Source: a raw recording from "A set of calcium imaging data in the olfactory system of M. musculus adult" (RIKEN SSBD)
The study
In vivo two-photon GCaMP imaging of sensory neurons, their axon terminals in glomeruli, and mitral/tufted cells, comparing activity during nasal airflow (natural breathing, artificial sniffing or continuous flow) and during odors at several dilutions.

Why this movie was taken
It is one of a series of odor trials and was not chosen for what it shows. A living, tracheotomized mouse receives artificial sniffing, one cycle per 0.6 s (inferred). GCaMP3, brighter when calcium rises, is in mitral/tufted cells (dendrites in glomeruli, inferred). Acetophenone 1:100 (inferred from the label) is given for 12 s; onset near 55 s, so offset near 67 s, is inferred, not recorded. Both panels show the same 417 x 24 µm strip, 0.66 µm per pixel. Top: fluorescence. Bottom: dF/F against the mean of 48-53 s (black no change; red +30%, yellow +80%, white +150% or more; blue -25%, cyan -50%), blurred 4 µm. There are 267 frames, 0.105 s apart, each the mean of 3 scans, covering 48.0-75.9 s of an 81 s recording. Motion and bleaching are uncorrected, and detector offset is not subtracted.

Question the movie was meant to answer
Does mitral/tufted calcium signal change with the sniff cycle or around odor exposure, and if so where, when and in which direction?

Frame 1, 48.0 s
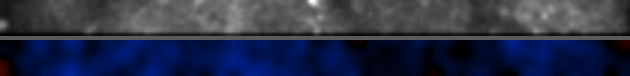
The mitral and tufted cells, the output neurons of the olfactory bulb, are in the interval before odor, and their calcium is slightly low. They probably show here as GCaMP3-filled dendritic tufts. The brighter, mottled neuropil patches, each several tens of micrometres or more across and separated by dimmer gaps, fit glomeruli, though a strip 24 µm deep cuts across them and cannot show their outlines. The small intense spot between patches could be a cell body or a thick dendrite.

In other work, sensory axons carrying one receptor type converge on a glomerulus and excite its tufts with glutamate, while periglomerular and granule cells inhibit them. Airflow alone can drive this circuit, since sensory neurons also respond to mechanical pressure. Artificial sniffing may therefore impose a rhythm on the cells, and acetophenone, expected near 55 s, will test whether odor adds to it, suppresses it or reshapes it, glomerulus by glomerulus.

At this moment GCaMP3 sits modestly below its own 48-53 s mean across most patches, with one stretch near that mean. So broad a dip suggests a shared low phase between sniff-driven inputs, but tissue movement or focus shift could also produce it, and one frame cannot show a cycle.

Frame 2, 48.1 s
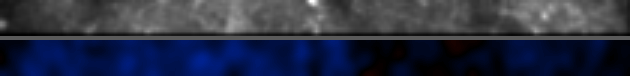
The mitral and tufted cells stay in the same slightly low calcium state. Tufts on one side of the intense spot remain modestly below their 48-53 s mean. Beyond the spot the dimmer stretch is still near its mean, and the brightest, speckled patch past it has moved a little closer to its own. That step is no larger than the mottled frame-to-frame variation elsewhere, so I would not call it a response.

If the difference between the two sides persists, it could mean that the glomeruli follow the sniff at different phases or strengths. One 0.1 s step is only about a sixth of a sniff, and GCaMP3 reports calcium with a lag and slow decay, so the rhythm cannot be judged yet. The intense spot and the speckles have kept their places, which makes a sideways tissue shift less likely as the cause of the low signal, though a change in focus remains possible.

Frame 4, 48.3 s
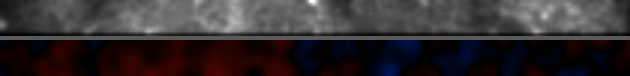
The mitral and tufted tufts on the side of the intense spot away from the speckled patch are now gaining calcium together. Within about 0.2 s their GCaMP3 signal climbs from roughly a tenth below its 48-53 s mean, through that mean, to slightly above it. The rise spans several patches and stops close to the spot. Beyond it, the dimmer stretch stays near or just below its mean, and the speckled patch only recovers to about its own.

Odor is not expected for several seconds, so airflow is the likelier drive: sensory axons probably release glutamate with each sniff, depolarizing the tufts and letting calcium in. The dimmer stretch may receive weaker input, more inhibition or a different phase. The landmarks hold still and the rise has a regional boundary, so a uniform focus shift fits less well, though a tilt of the tissue could still contribute. One upswing fits a 0.6 s cycle, but only repeats can establish it.

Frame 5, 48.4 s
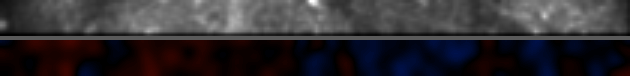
The tufts that gained calcium at 48.3 s are holding it, with no further rise: their GCaMP3 signal stays slightly above its 48-53 s mean, though a little patchier. A plateau would fit a brief sniff-driven input that has passed its steepest phase, with GCaMP3's slow decay holding the signal up, but a single step cannot separate a peak from a pause.

Beyond the intense spot, the dimmer stretch sits slightly further below its mean, over a somewhat wider area, and parts of the speckled patch have slipped below theirs. These dips are shallow and close to the usual mottling, so I would not call them inhibition. If they recur whenever the other side is high, opposite sniff phases or lateral inhibition through periglomerular or granule cells would become plausible. For now, the contrast between the two sides has lasted two frames, about 0.1 s apart, and a slight tilt of the tissue could still mimic it.

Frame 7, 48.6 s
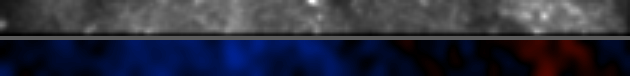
The mitral and tufted tufts on the broad side of the intense spot have lost the calcium signal they gained. Their GCaMP3 falls from slightly above its 48-53 s mean to slightly below it in one 0.1 s step, then deepens to roughly a tenth below. The speckled patch goes the other way, rising about 4-5% above its mean and staying there, while the dimmer stretch between remains mostly near its own.

Low, high and low again in about 0.6 s matches one sniff, as expected if airflow drives sensory axons and glutamate release falls between sniffs. Opposite phases could mean that glomeruli receive airflow input at different times, or that one group is inhibited while another is excited, but the speckled rise is too small and too brief to establish either. Its internal strands look crisper as it brightens, which more calcium in the tufts or a better focus could both produce. Tissue tilting is a weak explanation for the broad fall, because the loss is largest in the middle of the broad stretch, smaller toward both ends and absent in the dim stretch, rather than growing steadily along the strip.

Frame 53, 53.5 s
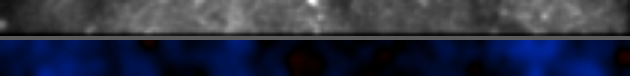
The mitral and tufted cells are still before odor, and two kinds of activity share the strip: a steady sniff rhythm in the broad stretch and a slower swing in the speckled patch. In the latest cycle the broad stretch climbs from modestly below its 48-53 s mean to a peak about a tenth above it in roughly 0.2 s, then sinks below again by 53.5 s. This has repeated every 0.6 s since 48.6 s, which supports airflow-driven sensory input. The rise, about 160 µm wide, probably spans more than one glomerulus. It ends near the spot, and the dim stretch beyond shows almost no rhythm; the outermost patch follows more weakly, a few percent either way, and is low in this cycle. Such borders fit differing glomerular input better than a whole-field focus shift.

The speckled patch does not follow the sniffs. Its calcium builds to about a fifth above its mean at 50.0 s, drains to about 17% below by 52.3 s, and has partly recovered to about 10% low. A swing lasting seconds and confined to one patch fits shared spontaneous excitation of one glomerulus's tufts, so the opposite phase suggested at 48.6 s was probably the start of that slow climb.

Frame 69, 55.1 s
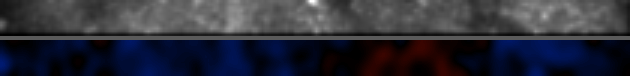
The mitral and tufted tufts in the speckled patch have produced a second slow calcium transient, independent of the broad stretch's sniff rhythm. From about a tenth below its 48-53 s mean at 53.5 s, their GCaMP3 reached about a fifth above it at 54.4 s, as high as at 50.0 s, then declined to slightly below it by 55.1 s. Over that decline the broad stretch went through another cycle, peaking about 6% above its mean near 54.8-54.9 s and falling below it again.

A recurring swing that spans the patch while the dim stretch beside it stays within a few percent of its mean fits shared activity in one glomerulus better than tilting or focus drift. In other work, mitral and tufted cells of the bulb excite one another through gap junctions as well as chemical transmission (PMC12637039), which could let tufts rise together. The transient precedes the inferred odor onset and has an earlier equal, so it is probably spontaneous or loosely airflow-triggered.

The dimmer stretch is now slightly above its mean, as the broad stretch falls. This may be a later sniff phase, but it is too weak and brief to call an odor response.

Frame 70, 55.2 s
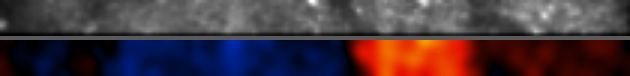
The mitral and tufted tufts in the dimmer stretch have begun a strong calcium response. Their GCaMP3 jumps from slightly above its 48-53 s mean to roughly a third to a half above it within 0.1 s, across about 80 µm. That width, the sharp borders and the near-simultaneous rise fit one glomerulus whose tufts share sensory input. Acetophenone has probably reached its receptors, so that sensory axons release glutamate and calcium enters the depolarized dendrites. The slight rise at 55.1 s, which I called too weak, may have been its start.

The match to the inferred odor onset supports this, but a spontaneous burst like the speckled patch's remains possible until the response persists or repeats with sniffs. Small bright structures, probably dendrites, stand out as the tufts fill with calcium, and neighbouring landmarks hold still, so movement is unlikely.

The broad stretch stays about a tenth low, as expected at its sniff trough, so this is no evidence of inhibition. The speckled patch rises only slightly above its mean.

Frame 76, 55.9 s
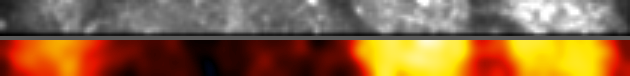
Mitral and tufted tufts in at least three probable glomeruli are now responding, each with its own timing, as expected if acetophenone drives receptors of differing sensitivity. The formerly dim stretch leads: its GCaMP3 reaches roughly 90% above the 48-53 s mean by 55.4-55.6 s, sags to about 75% at 55.8 s, then climbs again to about 100%. That second rise, roughly 0.7 s after the first, makes the one-off spontaneous burst allowed at 55.2 s unlikely and suggests that the next sniff renewed the odor input.

The outermost patch beyond the broad stretch follows, peaking near 70% at 55.6-55.7 s and partly declining. The speckled patch rises more slowly, to about 85% by 55.8 s, and holds. Weaker receptor binding or local inhibition could delay it.

The broad stretch keeps its sniff rhythm, but this peak, about 25%, is more than double earlier ones. It may receive weak odor input, or out-of-focus light from active neighbours. No region shows suppression.

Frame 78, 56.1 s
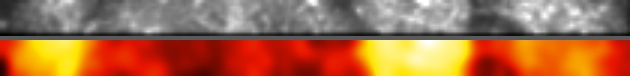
The mitral and tufted tufts are entering another sniff cycle, and the glomeruli are clearly out of step. The formerly dim stretch tops out first, its GCaMP3 edging from about 100% to 110% above the 48-53 s mean by 56.0 s and then holding. The outermost patch climbs from about 60% to 85% for a second time, so its odor response also appears to be renewed by sniffing.

The broad stretch rises from near its mean to about 25% above it, mostly in the last 0.1 s. It had been low while the dim stretch was already near 100%, so stray light from that neighbour, which I allowed at 55.9 s, is now a poor explanation; its own airflow input, perhaps with weak odor drive, fits better.

The speckled patch falls instead, from about 80% to 55%, as others rise. Its input may arrive later in each sniff, or periglomerular and granule cells may be curbing it. It stays well above its mean, so this is a waning response rather than demonstrated suppression.

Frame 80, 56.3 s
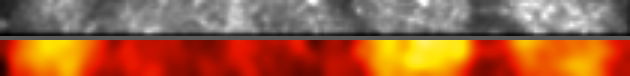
The mitral and tufted tufts that led the second odor-period cycle are now passing their peak and clearing calcium, still in the order in which they responded. In the formerly dim stretch, GCaMP3 falls steadily from about 110% to roughly 85% above its 48-53 s mean. The outermost patch holds near 85% until 56.2 s, then slips to about 75%. The broad stretch edges up until 56.2 s and then dips by several percent, with its weaker rhythm riding on a raised level. Sensory glutamate release has probably fallen between sniffs, while calcium pumps and slow GCaMP3 decay leave signal to carry into the next cycle.

The speckled patch stops falling and stays near 50-55%, so its low point comes as its neighbours begin to decline. That fits either later input or relief from lateral inhibition, but a renewed rise is not yet clear. Landmarks hold still, so movement is an unlikely cause of these staggered changes.

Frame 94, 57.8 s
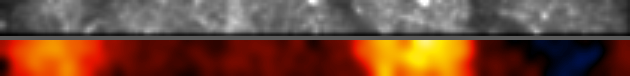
The mitral and tufted tufts have begun to separate about 2.5 s into the inferred odor: one group has dropped out, one is waning sniff by sniff, and two continue. Those in the speckled patch gained calcium once more, from about 50% to 60% above their 48-53 s mean at 56.5 s, together with the dim stretch and about 0.2 s before the broad stretch. They then fell to under 10% by 57.1 s and stayed near or up to a tenth below through the next sniff. That small rebound suggests that one more sniff still drove them, with different timing from the broad stretch, before the response ended. Receptor adaptation or recruited periglomerular and granule-cell inhibition could end it. The patch was similarly low before its pre-odor transients, so this may be its quiet state rather than suppression.

The formerly dim stretch still follows each sniff, but its peaks step down from about 105% at 56.6 s to 90% at 57.1 s and 73% now, with a dip to about 40% at 57.6 s. The outermost patch and broad stretch peak around 57.3-57.5 s, at roughly 70% and 30%, while the dim stretch is already falling. This repeated lag fits glomerulus-specific input timing, and the shrinking peaks suggest progressive adaptation in the strongest responder.

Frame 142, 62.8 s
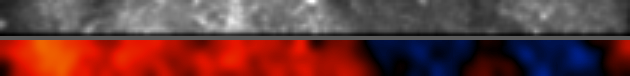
The mitral and tufted tufts in the formerly dim stretch have stopped responding, although acetophenone should still be present until about 67 s. Their response faded sniff by sniff: peaks of about 50% above the 48-53 s mean at 58.3 s, 25% at 59.6 s and 10% at 60.7 s, until no clear rise remained after about 61.5 s. GCaMP3 is now about 4% below its mean, with no clear rhythm. So graded a decline fits progressive adaptation of the sensory input, or inhibition that grows with each sniff.

The outermost patch waxes and wanes instead: it weakened near 59 s, returned to its early maximum at 59.8 s, and now swings between about 35% and 55%. The broad stretch still swings from near its mean to about 25%. Odor delivery and airflow therefore have not simply failed. In other work, raising concentration turned steady sniff-by-sniff glutamate signals into strongly adapting ones in many glomeruli, and suppressed mitral/tufted calcium nearly always came with reduced glutamate input (PMC8059884), which favours lost sensory drive over lateral inhibition here, though this movie does not report glutamate.

The speckled patch sits about 7-13% low, no deeper than its pre-odor trough at 52.3 s. Inhibition is possible, but bleaching or its own quiet state could also explain this.

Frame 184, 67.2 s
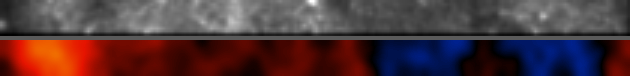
The mitral and tufted tufts remain split near the inferred odor offset: two groups follow the sniffs and two are quiet. The outermost patch is still driven, and more strongly than at 62.8 s. After a low near 63.0 s its sniff peaks recovered, and in this cycle GCaMP3 climbs from about 35% above its 48-53 s mean at 66.7 s to about 65% at 67.0 s, then sinks to near 45%. Any loss of response here was therefore neither steady nor lasting; sniff-to-sniff variation in input or inhibition could explain it.

The broad stretch peaks alongside it, swinging from about 5% to 25% and back to 10%. During odor its sniff rhythm is about 40% larger than before odor, on a raised level, so odor probably adds some drive to the airflow input, with each sniff as well as steadily. The present fall is an ordinary sniff decline, not evidence of odor leaving.

The formerly dim stretch sits about 6-9% low and the speckled patch about 10-15% low, without clear rhythm. The gap between them stays slightly above its mean, which argues against uniform bleaching and makes lost excitatory drive or local inhibition likelier, although these dips are small.

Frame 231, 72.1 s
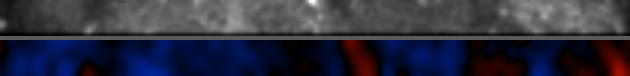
The mitral and tufted cells lost their odor-evoked calcium right after the inferred offset, leaving mainly the airflow rhythm. In the outermost patch, GCaMP3 drained from about 45% above its 48-53 s mean at 67.2 s to near that mean by 67.8-67.9 s, without the renewed rise that the next sniff should have brought. Acetophenone had probably left its receptors, ending sniff-by-sniff glutamate release, so calcium pumps could clear the tufts within about one sniff. The patch now stays between its mean and roughly a tenth below.

The broad stretch dropped at the same time, its peaks shrinking from about 25% at 67.0 s to 11% at 67.6 s and 6% at 68.2 s. It still cycles, from about 6% below its mean to 6% above at 71.8 s and back, slightly less than before odor. Losing both the raised level and the enlarged swing supports odor drive added to airflow input.

The formerly dim stretch was lowest, about 9% under its mean, near 67.5-68 s and has crept up to about 5% low. Bleaching would not reverse, so a slowly fading after-effect is likelier, though tissue drift is still possible. The speckled patch fell to about 17% low near 71 s, then returned close to its mean by 71.7-72.0 s, consistent with its own spontaneous swings.

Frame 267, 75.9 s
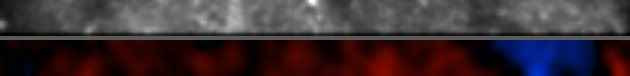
The mitral and tufted tufts in the formerly dim stretch are active again, about 8 s after the inferred odor offset. Their GCaMP3 drifts back to its 48-53 s mean by about 73.8 s, then rises in steps, peaking about 6% above it at 74.4 s, 9% at 75.0 s and 16% at 75.6 s, and is about 9% above now. Bleaching cannot explain a low period that reverses; a slowly fading after-effect, such as receding inhibition or recovering receptors, fits better. The peaks come one sniff apart and each about 0.2 s after the broad stretch's, so airflow is probably pacing them rather than one spontaneous burst. Before odor this stretch barely rose above 6%, so the tufts may be rebounding beyond their resting state.

During odor the dim stretch led the broad stretch by about 0.2 s, so its drive has changed timing. The broad stretch keeps a slightly smaller version of its pre-odor rhythm, roughly 5-7% either side of its mean, and the outermost patch is near its mean.

The speckled patch is about 10% low, nearing its mean only briefly at 75.6-75.7 s, when the dim stretch is high and the broad stretch low. A late sniff phase or airflow-linked inhibition is possible, but two small rises cannot establish it. Rhythmic tilting is unlikely, since the broad stretch's rhythm stops at a sharp border and structures hold their places.

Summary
Mitral and tufted cell tufts combine airflow and odor input glomerulus by glomerulus. Sensory axons probably excite them with glutamate, calcium enters, and GCaMP3 brightens. Before odor, the broad stretch cycles about 7% either side of its 48-53 s mean every 0.6 s, the outermost patch follows weakly in phase, and the dim stretch shows almost no rhythm. The speckled patch swings slowly instead, about 20% up at 50.0 and 54.4 s and 17% down at 52.3 s.

From 55.1-55.2 s, close to the inferred odor onset, the formerly dim stretch responds first, reaching about 110% above its mean by 56.0 s. The outermost and speckled patches follow, each peaking near 80%. The speckled response ends by 57.1 s after one small rebound. The dim stretch fades sniff by sniff and is silent after about 61.5 s. The outermost patch responds throughout, waxing and waning, then collapses within about one sniff from 67.2 s. The broad stretch rides on a raised level with a swing about 40% larger, and loses both at the same time. From 73.8 s the dim stretch rises above its mean in sniff-spaced steps, to 16% at 75.6 s.

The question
Largely answered. Calcium changes with the sniff cycle in the broad stretch before, during and after odor, at 1.67 cycles per second, and more weakly in the outermost patch. It rises strongly around odor in three probable glomeruli, for about 2, 6 and 12 s. The 12 s from first rise to collapse matches the stated exposure; the onset time itself was inferred from such signals, so its match is not independent. Three other acetophenone trials of this field show the same onset, order and durations.

Decreases are weak: the dim stretch sinks by less than a tenth and the speckled patch by 10-17%, within its pre-odor range. These do not demonstrate inhibition. Tissue shifted sideways by less than half a micrometre, too little to create the main responses. Without an airflow trace, phase relative to inhalation is unknown, and all four trials used the same odor with no blank, so odor specificity is not established.

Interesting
1. The strongest responder relative to its mean stops during odor while the outermost patch continues, and it does so in all four trials. This could reflect adapting sensory input or growing local inhibition. In other work, suppressed mitral/tufted calcium nearly always accompanied reduced glutamate input (PMC8059884), favouring the former. I am confident of the difference, not of the cause; dim baselines also inflate dF/F. Image glutamate or sensory terminals with tufts across dilutions, then block GABA receptors locally.

2. The dim stretch leads the broad stretch by about 0.2 s during odor but lags it by about 0.2 s when it becomes active again afterwards. Odor may advance its input, and airflow may drive it late. Both signs recur in the other trials, and so does the late rise, so I am fairly sure of the timing; the mechanism is a guess. Align trials to recorded airflow, with faster imaging.

3. The speckled patch swings over seconds before odor, and the size and times of its swings differ between trials, as expected of spontaneous activity shared by one glomerulus's tufts. Its apparent opposite phase to the broad stretch (48.6 and 75.6 s) is not maintained, so I set little store by it before and after odor. Stop airflow to see whether the swings persist, and block gap junctions or glutamate receptors to test what joins the tufts.

